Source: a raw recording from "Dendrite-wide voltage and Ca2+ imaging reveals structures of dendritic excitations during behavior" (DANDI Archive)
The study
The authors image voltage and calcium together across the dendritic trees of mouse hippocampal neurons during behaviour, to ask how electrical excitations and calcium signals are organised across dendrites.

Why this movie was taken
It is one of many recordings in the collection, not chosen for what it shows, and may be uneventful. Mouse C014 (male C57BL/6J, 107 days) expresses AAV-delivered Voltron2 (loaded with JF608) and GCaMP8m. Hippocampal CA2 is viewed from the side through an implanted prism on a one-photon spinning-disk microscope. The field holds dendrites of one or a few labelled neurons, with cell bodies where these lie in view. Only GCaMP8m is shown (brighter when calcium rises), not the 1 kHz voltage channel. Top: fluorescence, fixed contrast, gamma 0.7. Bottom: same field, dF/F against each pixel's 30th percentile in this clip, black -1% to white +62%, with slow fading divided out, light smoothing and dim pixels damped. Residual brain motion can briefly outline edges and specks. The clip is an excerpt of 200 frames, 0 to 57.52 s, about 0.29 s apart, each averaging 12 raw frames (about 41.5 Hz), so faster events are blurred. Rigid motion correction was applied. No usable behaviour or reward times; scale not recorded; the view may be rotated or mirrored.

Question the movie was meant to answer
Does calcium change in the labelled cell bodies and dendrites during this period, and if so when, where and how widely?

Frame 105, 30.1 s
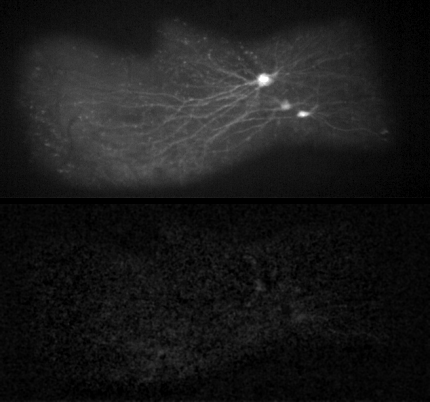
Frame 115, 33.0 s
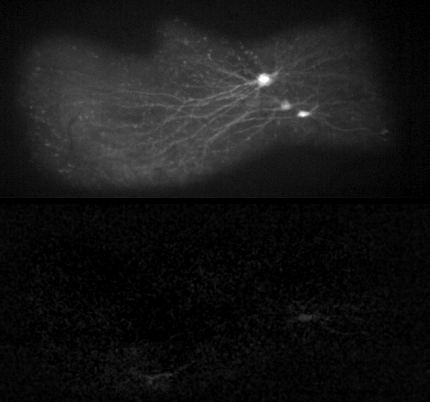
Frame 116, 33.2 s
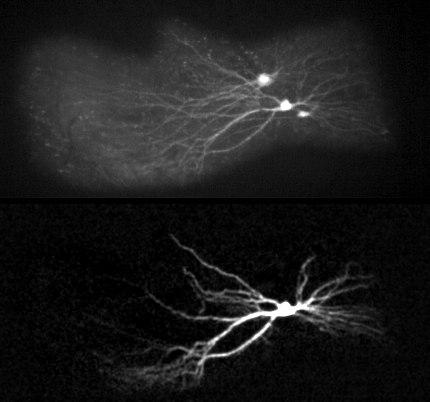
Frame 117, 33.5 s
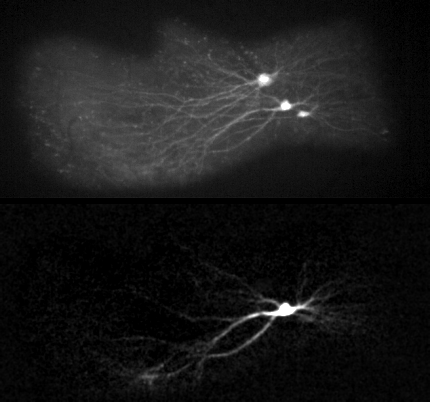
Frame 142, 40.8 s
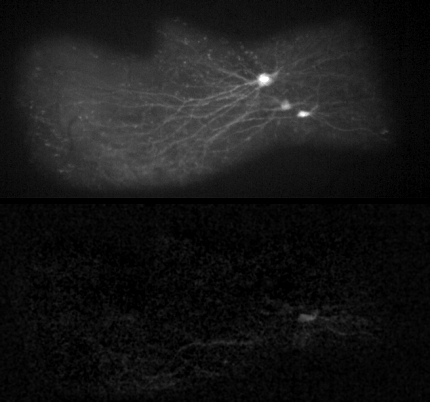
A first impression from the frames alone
A distal segment is active just before a whole-cell burst and re-brightens repeatedly after it. Seen: a distal segment with a side branch is raised at 33.0 s. The small neuron fires strongly at 33.2 s. At 33.5 s a distal stretch in the same region brightens while most of that cell's thin branches fade, and it returns at 34.7 and 35.8 s. Established: passive clearance does not make one branch brighten while its neighbours decay. Inference: either distal input or a dendritic spike preceded and outlasted the burst in this neuron's own tuft, or an overlapping fork belonging to another cell was active at the same time. The order input, burst, then persistent distal events would be notable if one cell owns both.

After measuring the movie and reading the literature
Far-end dendrite flickers not tied to the burst
Thin far-end dendrites really do light up just before and after one neuron's calcium burst, but they are branches of a tuft that flickers on its own throughout the clip and whose stem does not follow the bursting neuron's trunk, so with only one burst the apparent order is no more than chance would give.

What could not be tested comes first. Voltage and unaveraged calcium were not available, the small neuron bursts once in the clip, and the tuft's stem fades before any soma. My first candidate owner, a dim soma at (273,101), failed its test: the stem lies within 2 px of its ridges in only 3 of 12 columns (4 of 12 at a second event) and its soma is not raised in tuft events.

The raw observation is real. At 33.0 s a thin distal dendrite lights (contrast 4.3%, noise 0.7%) one frame before the small neuron at (285,105) fires. At 33.5 s, with the tree at a median 0.31 of its peak, the distal tip box is at 1.13; it lights again at 34.7 and 35.8 s after returning to baseline. Image shift is at most 0.02 px.

It is not one segment, however. Branch A is lit before the burst; in 3 of 3 later events (frames 118, 121, 125) a parallel branch about 10 px away, B, is the stronger. Both are arms of what looks like one tuft, lit with no soma in frames such as 34. Of 43 active frames in 200, 33 lie away from any burst. Activity around one burst is unremarkable: p = 0.32 before, 0.42 after.

Does the bursting cell own the tuft? Probably not (about 0.65). The tuft's stem is positive in 10 of 10 usable strong events and runs 5-9 px from the burst cell's trunk at x = 210-218; on that trunk the signal is negative in tuft events (-0.92 +/- 0.21, n = 29). Against this reading, the separation shrinks to 3-5 px further along, the stem points towards a cluster that includes the small soma, and one branch runs within 1-2 px of the burst cell's. A third soma at (303,113) is weakly raised in strong events (0.52 +/- 0.21, n = 8) but not clearly in all 29 (0.24 +/- 0.22).

The flickers and their branch selectivity are seen. Local spikes or clustered input as their cause, and which cell owns them, are untested. One-photon overlap can create the appearance of one cell owning both; 0.29 s averaging and the short excerpt limit any claim about order, but they do not create the branch signals.

The sequence was seen in 0 of 5 other movies; soma-less distal branches in 2 of 5. The nearest paper I opened reports distal, soma-weak calcium spikes in awake CA3 cells with known parents (PMC13475495). What is left is at most one CA2 tuft of unknown owner. The source preprint could not be read.

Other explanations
1. The burst cell's own tuft (input or dendritic spike, burst, persistent events): about 0.35 for ownership, under 0.15 for the full causal order. For: the paths lie inside its tuft area; the stem's last visible part points towards the group of somata that includes it; the tip outlasts decay; the upper branch runs within 1-2 px of one of its branches at x = 180-190; bursts can leave distal tuft dark. Against: the trunk mismatch above; one burst only.

2. The third soma at (303,113): about 0.25. For: strong events 0.52 +/- 0.21 (n = 8) against -0.02 null. Against: over all 29 events only 0.24 +/- 0.22; the line from the stem end to it is 0.10 +/- 0.13, positive in 5 of 10.

3. The dim soma at (273,101): about 0.15. For: tuft root 0 and 4 px from its upper branch at x = 208 and 215. Against: a check, above.

4. A cell out of focus or out of view: about 0.25. For: stem fades before any soma. Against: nothing direct.

5. A and B owned by different cells (overlaps with the others): about 0.25. For: they often light separately (r = 0.39); the continuation of A at frame 115 is ambiguous, 1.6 towards the tuft against 0.7 rightward, noise 0.64 and 0.40. Against: both exceed threshold together in 7 frames (8, 32, 34, 35, 36, 38, 117).

6. Uneven decay: under 0.05 (ratio 1.13; return to baseline before 121 and 125).

7. Processing. Motion: residual shift at most 0.02 px. Projection: one-photon overlap can create the appearance of one cell owning both and is the main hazard. Averaging 12 raw frames (0.29 s) could place events in order or together wrongly, and hides order inside frame 116. Excerpting 57 s leaves one burst. None of these creates the thin branch signals themselves; averaging and excerpting do limit the claimed order.

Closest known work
Nearest: PMC13475495 (passages opened). CA3 pyramidal cells in navigating mice: fast dendritically initiated Ca2+ spikes, strong in distal apical dendrite and small or undetectable at the soma, often followed by raised activity for seconds; cross-talk from other cells excluded as a contaminant. Same: distal, soma-weak calcium events in awake hippocampus. Differs: CA3, two-photon, dendrites matched to parent somata, many cells and events. Left as new here: at most one CA2 tuft in one clip, owner unknown.

PMC4270080 (passages opened). CA2 slices: distal input starts dendritic Na+ spikes that drive output; it leaves open whether they occur in awake animals. Same cell type; electrophysiology in slice.

PMC6974354 (passages opened). V1 layer 5: branch-specific tuft events about 3% of transients. Differs in region and in finding them rare.

Not opened: PMC8612760 (abstract), PMC9249394 (abstract).

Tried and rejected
- The dim soma as named owner: proposed from a check at two columns (x = 208, 215), then tested over 12 columns and by event average and dropped.
- First soma boxes used contact-sheet coordinates and missed the somata (a check labels are wrong); replaced by measured peaks.
- The frame-115 brightest-pixel mask mixed in neuropil; replaced by flank-subtracted paths.
- A and B as one segment: rejected.
- Path-to-tree overlap was uninformative: paths fall within 2 px of several trees (for example upper branch 15 of 19 on the frame-122 tree, 7 of 19 on the burst tree; B 4 of 8 and 2 of 8), partly because a noisy frame has many peaks.
- Far-left segment of frame 143: no crossings above threshold.
- Tuft activity before the brightest neuron's bursts: 0 of 7. Bright-soma signal is lower in tuft events (-0.70 +/- 0.34; strong -2.14 +/- 0.70); unexplained, possibly recovery from bursts.
- Automatic candidates in other movies were often motion edges.

